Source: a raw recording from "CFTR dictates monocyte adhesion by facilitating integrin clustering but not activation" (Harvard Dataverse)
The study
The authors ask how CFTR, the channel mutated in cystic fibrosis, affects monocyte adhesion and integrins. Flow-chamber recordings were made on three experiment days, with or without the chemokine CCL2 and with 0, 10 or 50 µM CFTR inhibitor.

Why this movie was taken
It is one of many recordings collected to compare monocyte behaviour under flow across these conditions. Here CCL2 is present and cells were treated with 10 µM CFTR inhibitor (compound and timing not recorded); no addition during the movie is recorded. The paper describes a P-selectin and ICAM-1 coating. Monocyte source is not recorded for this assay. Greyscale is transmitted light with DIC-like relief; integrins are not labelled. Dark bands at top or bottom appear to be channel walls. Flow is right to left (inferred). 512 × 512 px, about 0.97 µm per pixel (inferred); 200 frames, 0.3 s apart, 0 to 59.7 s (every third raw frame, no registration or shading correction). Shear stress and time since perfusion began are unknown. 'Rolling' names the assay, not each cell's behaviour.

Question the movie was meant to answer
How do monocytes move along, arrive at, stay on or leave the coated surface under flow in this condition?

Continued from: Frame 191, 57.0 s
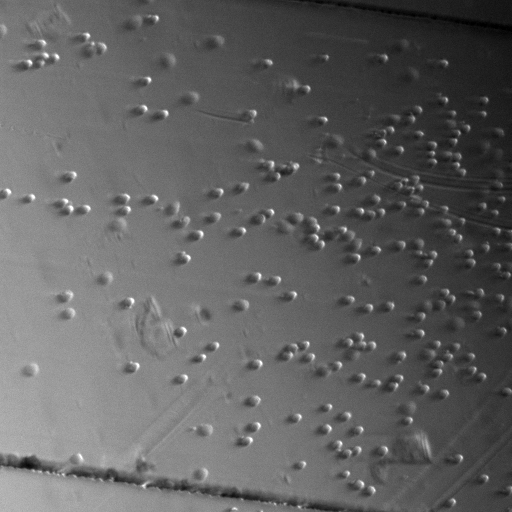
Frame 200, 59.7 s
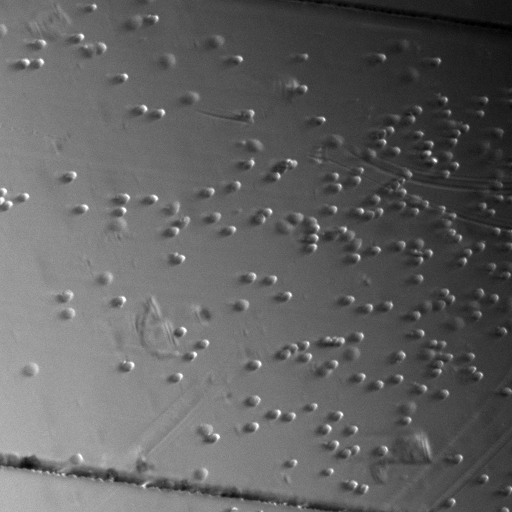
Groups keep shedding monocytes that regrip farther along the flow, so the movie ends with rolling and firm holding side by side rather than general arrest: of some 200 monocytes followed over the last 15 s, about half move less than 0.3 µm/s. Near the lower wall, one cell leaves its partner after 58.2 s, smears along the flow at 58.8 s and rests against a fixed blurred cell, about 30 µm away, by 59.4 s. In the lower mid-channel group, cells packed around another blurred cell advance roughly 20 µm between 58.8 and 59.4 s, then slow in a line; the blurred cell stays. P-selectin–PSGL-1 bonds probably failed and re-formed, perhaps helped by cell contact.

Downstream, a touching pair vanishes by 58.8 s as cells gather about 60 µm farther on, probably the same ones. Another monocyte lands just downstream of a lower roller by 59.4 s, again fitting neighbour-assisted capture.

The fastest solitary cells roll at 7–11 µm/s, but the typical roller still moves at about 2 µm/s. The blurred cells and more than a dozen crisp ones held for the full minute without visible spreading, which is firmer than rolling bonds usually allow, but integrin arrest and any effect of CFTR inhibition cannot be read from this movie alone.

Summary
Monocytes in the stream bind immobilised P-selectin through PSGL-1, whose short-lived bonds slow them into rolling. In other work, CCL2 then activates integrins, which grip ligands such as ICAM-1 and produce arrest. Here bond types and integrin state are inferred from motion.

In the first 7.5 s, many monocytes crept at 1–4 µm/s while about as many crisp cells, and all the blurred ones, held. Cells landed on bare coating (13.2 s) and near held neighbours (16.5, 22.8, 25.2 s). Some skipped and regripped (21.9–22.2 s) or apparently travelled to another held cell (42.0–42.3, 45.3 s). Clumps arrived at 30.9 and 47.7 s; the second fanned out into rollers by 50.1 s. The typical roller moved at 1.7–2.0 µm/s throughout; only the fastest reached 7–11 µm/s late on.

Monocytes on the coating nearly doubled, from about 100 to 200, so gains exceeded losses. Of 97 present at the start, 44, blurred and crisp, kept their places for the minute without visible spreading.

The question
In this condition monocytes arrive singly or in clumps, roll unevenly, pause beside neighbours, and leave or regrip, while about half hold firmly at any time. Frames at 0.0–15.0 s show rolling and capture, 21.9–22.2 s a skip, 47.7–50.1 s clump capture and dispersal, and 56.1–56.7 s probable loss.

The movie answers the behavioural question well, but 0.3 s gaps and crowding obscure identities and fast release, and depth complicates the blurred cells. Same-day recordings help: with the same measure over the first 15 s, under 10% of tracked objects were still in one field without CCL2 or inhibitor, about 88% with CCL2 alone, and 64% and 53% in this field and a second field of this condition. This fits CCL2-triggered arrest that is incomplete with the inhibitor. These are one or two fields from one day, the counts include some fixed marks, and time since perfusion began is unknown, so CFTR inhibition is a plausible cause, not a shown one, and integrins remain inferred.

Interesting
1. Monocytes switch from rolling to firm holding. Of 77 rollers followed for at least 20 s, 22 ended motionless, against 3 of 136 in the field without CCL2; only 3 of 72 held cells began to roll. One in the upper downstream part moves about 2.3 µm/s from 22.2 to 37.2 s, 0.4 µm/s to 47.7 s, then barely at all to 59.7 s. Gradual integrin arrest is likely, though dense ligand could contribute. Moderate confidence; test with β2-blocking antibody and activation-specific integrin reporters.

2. Held monocytes probably help recruit others, as known for monocyte secondary tethering through L-selectin and PSGL-1 [PMC6527602]. About 74% of 129 new attachments had a cell just upstream, against about 60% when landing sites were exchanged between times. Low to moderate confidence, because short hops can pass for landings and patchy ligand may contribute. Map P-selectin, block L-selectin or PSGL-1, and substitute inert beads for held cells.

3. The fast tail of rolling grows late while the typical speed does not: tracked cells above 4 µm/s rise from 2 of 43 rollers (0–15 s) to 11 of 94 (45–60 s). A general rise in shear is therefore unlikely; newer arrivals may have fewer bonds. Low confidence; track each cell by time since capture.

